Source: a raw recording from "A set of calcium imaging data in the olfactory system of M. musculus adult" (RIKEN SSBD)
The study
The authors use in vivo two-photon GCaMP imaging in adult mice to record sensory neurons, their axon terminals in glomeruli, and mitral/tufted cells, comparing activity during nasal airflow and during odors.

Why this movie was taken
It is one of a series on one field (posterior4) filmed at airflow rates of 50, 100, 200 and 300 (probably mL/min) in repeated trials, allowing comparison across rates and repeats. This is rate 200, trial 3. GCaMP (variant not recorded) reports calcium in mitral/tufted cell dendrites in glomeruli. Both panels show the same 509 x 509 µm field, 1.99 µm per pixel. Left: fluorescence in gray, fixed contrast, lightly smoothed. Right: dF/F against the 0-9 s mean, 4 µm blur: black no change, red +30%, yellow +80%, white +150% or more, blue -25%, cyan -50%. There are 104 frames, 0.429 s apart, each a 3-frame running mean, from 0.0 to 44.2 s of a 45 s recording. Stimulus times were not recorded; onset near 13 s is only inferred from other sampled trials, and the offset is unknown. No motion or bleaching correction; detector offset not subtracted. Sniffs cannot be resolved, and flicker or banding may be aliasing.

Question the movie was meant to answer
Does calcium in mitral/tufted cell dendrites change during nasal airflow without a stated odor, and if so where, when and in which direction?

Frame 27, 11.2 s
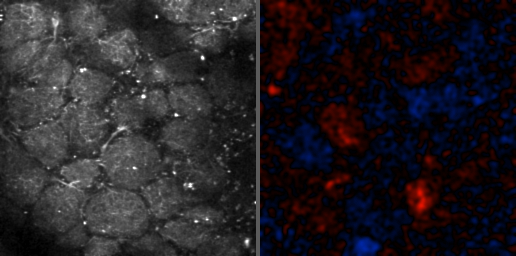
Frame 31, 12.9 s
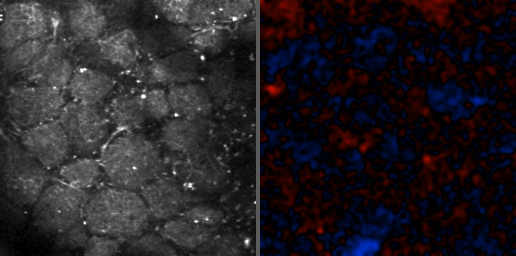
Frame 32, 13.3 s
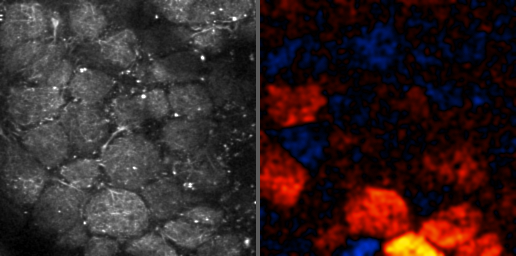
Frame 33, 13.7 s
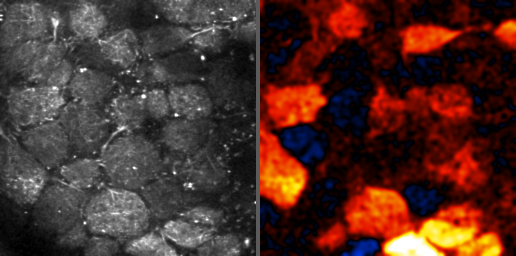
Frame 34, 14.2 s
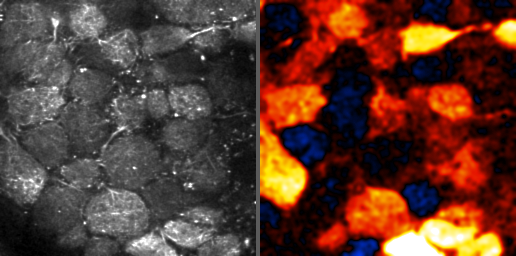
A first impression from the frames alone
Tufts spontaneously active before airflow tend to be those it suppresses; the quietest tufts are the most excited. Before 13 s, visible glomerulus-sized activity appears in the fibrous upper-middle tuft (7.3 s), the V-streak tuft (to 11.2 s), the tuft right of the large lower one (9.9-11.2 s) and the upper-left corner (about 12 s). All four dip during airflow, though the fibrous tuft rises briefly first. The V-streak tuft and the tuft right of the large lower one become clearly active after the probable offset. The wedge, right-edge and bottom-edge tufts show no clear spontaneous event yet respond most. Inhibition can lower calcium only where there is ongoing activity, so resting activity might predict response sign. This link is an inference from few glomeruli.

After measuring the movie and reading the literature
Airflow tends to quiet the more restless glomeruli
In one patch of one mouse's olfactory bulb, 12 of 16 glomeruli quieted by sustained airflow, and none of 7 excited by it, had above-median calcium wavering at rest, but the quietest glomeruli were not the most strongly excited.

Mitral/tufted tufts are not silent between stimuli. The first reader proposed that tufts active before airflow are those it suppresses and the quietest are most excited. I measured 29 tufts in this movie and five other trials of the same field.

What fails comes first. The quietest tufts are not the most excited: wedge, right edge and bottom edge rank 19, 24 and 21 of 29, and the truly quietest respond modestly. The V-streak tuft is among the least active here. Relative fluctuation does not predict the initial response (rho -0.25, p 0.19); dimness does better, partly because it is the denominator.

What is seen: three of the four named events are real, 14-22%, with independent pixel halves agreeing at 0.96-0.98. All four named tufts fall below baseline in all six trials. Across the field, above-median resting fluctuation occurs in 12 of 16 suppressed tufts, 2 of 6 in between and 0 of 7 excited. The correlation with sustained response is -0.59, survives brightness, pixel noise and motion, and holds when resting data come from other trials. It also survives position controls and appears, weaker, in 203 automatic tiles (-0.40). Single trials are negative in 6 of 6 but significant in only 4, not at rates 50 or 300. Within the suppressed or other tufts there is no gradient, so this is an enrichment, not a rule.

During late airflow, trial-averaged fluctuation falls in 16 of 16 suppressed tufts and 0 of 7 excited ones, but also in 3 of 6 in-between tufts. Quieting is therefore seen; that ongoing firing permits the drop, and that inhibition rather than lost excitation causes it, is untested.

Could processing create it? The 3-frame running mean, gray-panel smoothing and 8-bit display damp and quantise fluctuations in every tuft. A differential effect would have to act through brightness or pixel noise, and partialling both leaves -0.59. The smoothing may leak a little noise between pixel halves. The dF/F panel was not used. Trial averaging did not create the sign, which is present in single trials, but it makes the association look stronger. Saturated pixels were 0.1%. Offset was estimated, not known.

Limits: one field of one animal, regions drawn with the responses known, anesthesia and stimulus timing unrecorded.

Nearest opened paper: Homma and colleagues (PMC3578271) found overlapping background rates in excited and inhibited juxtaglomerular cells and concluded that background alone does not fix response type. Fink and colleagues (PMC13116878) state that basal activity permits graded decreases. What remains new is small: the airflow enrichment, with its controls. The probable source paper could not be read.

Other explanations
1. Resting brightness or GCaMP expression. F0 itself predicts late response (rho -0.47) and early peak (-0.50; -0.39 in absolute units, so partly a denominator effect). Partialling F0 leaves -0.56 for late response. A contributor, and probably the better account of huge dF/F in dim wedge and edge tufts; as sole cause of the suppression link 12%.
2. Motion, shot noise, display scaling. Pre-stimulus shifts SD 0.02-0.04 px; split-half removes pixel noise; motion regression leaves -0.56. 5%.
3. Regression to the mean from events in the baseline. Held-out trials keep the link. 3%.
4. Regional signal shared by neighbors. Not supported: nearest-neighbor correlations are negative (-0.22 response, -0.17 fluctuation) and position controls leave the link. 8%.
5. Receptor types whose sensory cells fire more at rest are less driven by airflow, so sign and resting activity share an upstream cause. Untested; would need input imaging in this field. 30% as the main cause of the association; compatible with the permissive explanation.

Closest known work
Nearest, opened (passages): PMC3578271, Homma 2013. Inhibited odor responses in mouse juxtaglomerular cells and glomeruli, with background spiking; considerable overlap in background rates of ON and INHIBITED cells, so response type is not determined solely by background rate. Same question and a compatible answer. Differs: cells, odors and spikes rather than mitral/tufted tufts, airflow and calcium fluctuation. Left as new: the 12/16 versus 0/7 enrichment for odorless airflow and its persistence after brightness and cross-trial controls, in one field.
PMC13116878, Fink 2026, opened (passages): stable glomerular basal-activity map, fluctuations in high-ratio glomeruli, statement that basal activity enables graded decreases. Same principle; passages read do not correlate basal level with airflow response sign.
PMC11908152, opened (passages): suppressed mitral/tufted glomeruli in awake mice attributed to inhibition; odors, no resting-fluctuation predictor in passages read.
PMC3610170: not opened, title and opening only; mitral/tufted dynamics in anesthetized and awake mice.
Recalled and not found by search: Kollo 2014, silent mitral cells dominate odor responses; a lead only.

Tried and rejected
Event peak height instead of shared SD: weaker (-0.15 to -0.57 per trial with late response). Absolute-fluorescence fluctuation: stronger (-0.70 late, -0.51 early) but tied to brightness, so not preferred; it is the one version in which the early response is also predicted. No detrending: -0.69, inflated by shared slow drift. Short windows with quadratic detrending: -0.41, p 0.028. Link with offset rebound: vanishes after detrending (0.38 to 0.06). Trial-to-trial resting level against suppressed floor: slope 0.16, r 0.46, n 64, compatible with a common floor or with fluctuations simply decaying. Dropping g160, right-of-large and the four strongest edge/wedge responders: -0.53. My earlier statement that unmodulated tufts show no drop was too strong: 3 of 6 fall. My earlier worry about spatial clustering was not borne out.

